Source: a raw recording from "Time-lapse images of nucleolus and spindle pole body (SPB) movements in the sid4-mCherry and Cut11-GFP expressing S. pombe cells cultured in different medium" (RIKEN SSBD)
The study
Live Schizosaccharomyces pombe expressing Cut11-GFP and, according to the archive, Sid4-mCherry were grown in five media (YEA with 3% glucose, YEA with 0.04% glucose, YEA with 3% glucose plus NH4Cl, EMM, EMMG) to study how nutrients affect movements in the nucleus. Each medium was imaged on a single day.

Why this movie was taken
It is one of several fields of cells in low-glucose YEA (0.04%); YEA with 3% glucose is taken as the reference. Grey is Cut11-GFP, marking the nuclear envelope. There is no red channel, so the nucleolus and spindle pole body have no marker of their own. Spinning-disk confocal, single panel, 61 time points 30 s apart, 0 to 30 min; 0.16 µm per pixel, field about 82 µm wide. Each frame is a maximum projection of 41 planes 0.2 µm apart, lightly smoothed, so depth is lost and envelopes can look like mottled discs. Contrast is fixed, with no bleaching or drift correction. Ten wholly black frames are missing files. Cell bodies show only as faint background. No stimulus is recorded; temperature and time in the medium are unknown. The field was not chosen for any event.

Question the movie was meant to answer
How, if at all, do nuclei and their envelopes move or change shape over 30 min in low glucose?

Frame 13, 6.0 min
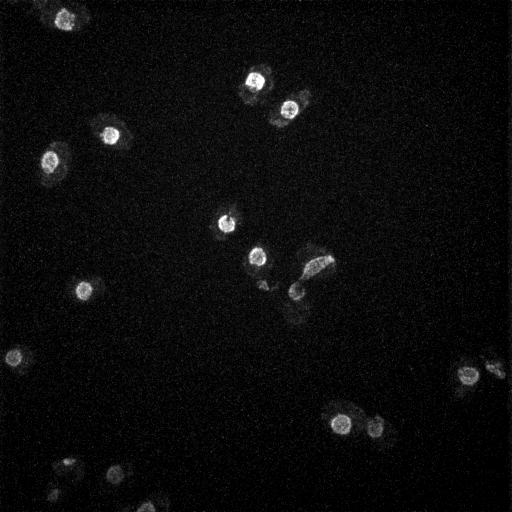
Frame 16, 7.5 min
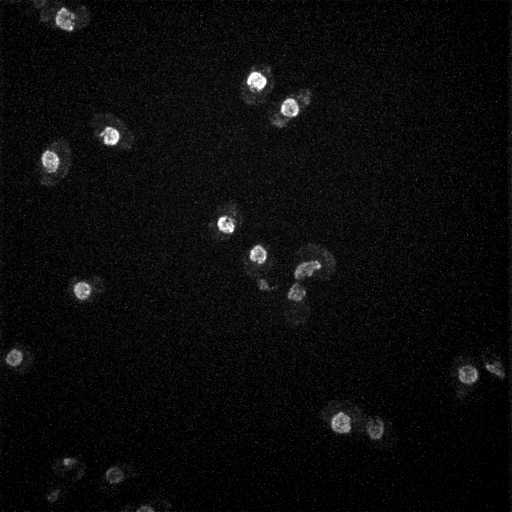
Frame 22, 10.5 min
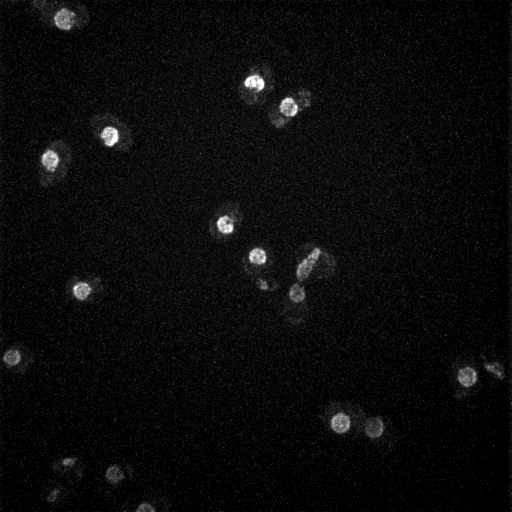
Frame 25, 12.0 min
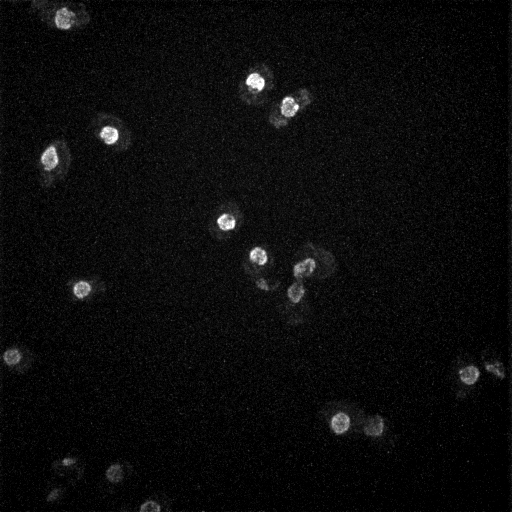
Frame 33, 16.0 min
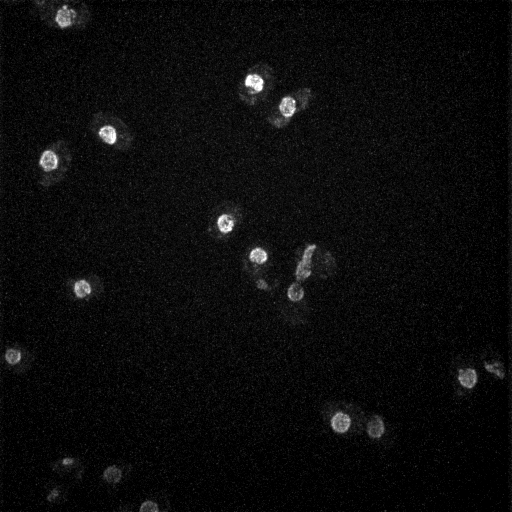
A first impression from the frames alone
One nucleus is drawn across its cell and released four times in a non-dividing cell. The nucleus becomes a spindle or club about 6 µm long at about 5.5-6, 10.5-11, 15-16 and 22.5 min, and shortens and crumples within about a minute or two each time. Other nuclei in the field barely deform. The amplitude and repeated release resemble dynein-driven pulling in mating or meiotic cells, but rich medium should suppress mating. Intranuclear microtubules or repeated failed spindle growth are alternatives. Its confinement to one closely apposed pair suggests a cell state rather than a general low-glucose effect.

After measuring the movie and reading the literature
One yeast nucleus stretches and recoils four times
In one pair of joined fission yeast cells, one nucleus is stretched four times in 30 minutes from a fixed point at the neck to the far side of its cell and springs back each time, which looks like, but is not proved to be, the known dragging of nuclei after yeast cells mate.

One of two nuclei lying on either side of a narrow neck between two cell lobes is drawn out to the far edge of its lobe and let go, four times in 30 min. This is one nucleus of one pair, in one movie of six. Measured from a fixed point in the neck, its far end peaks at 6.0, 10.5, 15.0 and 22.5 min at 6.4-6.9 um, against mostly 4-4.5 um between bouts. Projected area grows as it lengthens, and hooked and multi-pronged outlines appear on the way out and back. Maximum projection could foreshorten a turning body but would not make those outlines. The field drifts only about 2 px, and tracked nuclei typically vary by about 0.1 um. Missing frames leave bouts two and four incompletely sampled.

The end at the neck stays put, so the nucleus is stretched from a fixed base and not carried across the cell. The partner also protrudes, at about 8-8.5, 20-20.5 and 30 min. None of these coincides with an upper stretch and the two reaches are anticorrelated, but three episodes would all miss by chance about 40% of the time, and joint displacement of the pair could give the same sign. Taking turns is therefore not claimed.

The behaviour was seen in 0 of 5 other movies, and in 0 of 35 tracked nuclei in the three low-glucose fields. The large length changes viewed elsewhere were mitoses, irregular nuclei or tracking mergers. No comparable pair was noticed, so repetition in such pairs is untested.

The best explanation, about 60%, is a mating pair showing horsetail-type pulling with nuclei unfused or partly fused. Cell fusion, mating type, pole body, microtubules and dynein are unseen, so this mechanism is inferred. The nearest opened paper describes horsetail nuclei alternating between extended and compact shapes (PMC4831013). A moving tip with a lagging bulk is reported in csn1 mutants (PMC4359684), and unfused paired nuclei with twin horsetails in akr1 and tht1 mutants (PMC9845910). Rich medium is not a decisive objection, because losing PKA, which responds to glucose, permits sexual development there (PMC2901329).

Several results do not help this reading. Normal fusion takes about 14 min (PMC8061692), yet two bodies persist for 30. The bouts have no strong period, and neck signal exceeds cytoplasm only early on. The main rival is an intranuclear microtubule bundle pushing outwards (PMC1993828); newly divided sister cells are also possible.

The record has no paper and none was found. What remains new is only the setting of a known-looking movement, in a single pair.

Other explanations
1) Intranuclear microtubule bundle pushing the envelope out and then collapsing: about 22%. For: tapered tips, lifetime of minutes; interphase bundles make lemon shapes and tethers on ned1 overexpression (PMC1993828). Against: no mutation known here, and most of the nuclear body elongates.
2) Vegetative sister cells just after division, nuclei still linked or microtubules pushing near the septum: about 12%. For: neck signal cannot prove cell fusion. Against: the mitoses viewed part steadily with a bright straight bridge that breaks up, and repeated stretching was not seen after them.
3) Repeated failed spindle growth or a sick cell: about 5%. For: the pair is dimmer than its bright neighbours and a debris-like object lies alongside. Against: no spindle-like division sequence follows.
4) Drift, focus, projection or a turning rigid nucleus: about 1%. Drift is 2 px. Foreshortening in a maximum projection could change apparent length, but not give hooked, bent and multi-pronged outlines (frames 10-11, 19, 25, 48).
Within the zygote reading, one shared driver and two independent 'twin horsetails' cannot be separated.

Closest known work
Nearest: PMC4831013 (opened, passages): wild-type horsetail nuclei alternate between extended at the cell tip and compact. Same shape cycle; differs in sporulation conditions and in the nucleus travelling along the cell.
PMC4359684 (opened, passages): in csn1 mutants the protruding tip moves back and forth while the bulk does not follow. Same anchored-bulk look; differs in being a mutant after karyogamy.
PMC9845910 (opened, passages): akr1 and tht1 mutants have juxtaposed unfused nuclei and twin horsetail movements; envelope shown with Nup85-GFP. Same configuration; differs in genotype.
PMC3673945 (opened, passages): mal3 deletion or anti-microtubule drugs give twin haploid meiosis before karyogamy is complete.
PMC8061692 (opened, passages): wild-type fusion about 14 min, then about 215 min of horsetailing.
PMC1993828 (opened, passages): intranuclear bundles deform interphase nuclei; basis of rival 1.
PMC2901329 (opened, passages): PKA inactivation permits sexual development in rich medium.
Left as new: only the setting (nitrogen-rich, low-glucose medium, no known mutation) in one pair.

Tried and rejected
Whole-field drift: too small. General low-glucose deformation: 0 of 35 nuclei in three sister fields. Strict periodicity: autocorrelation weak. Lasting nuclear bridge: neck signal falls to near the cytoplasm level, not shown. Envelope passing from one nucleus to the other: summed signals rho -0.27, p 0.056, not significant; mask sums also rise because a stretched nucleus overlaps itself less in projection. Alternation of the partners: reaches rho -0.52 (moving neck estimate) and -0.57 (fixed neck), but the episode count is compatible with chance and joint displacement could produce the sign; claim withdrawn. A joint-displacement control was not run.

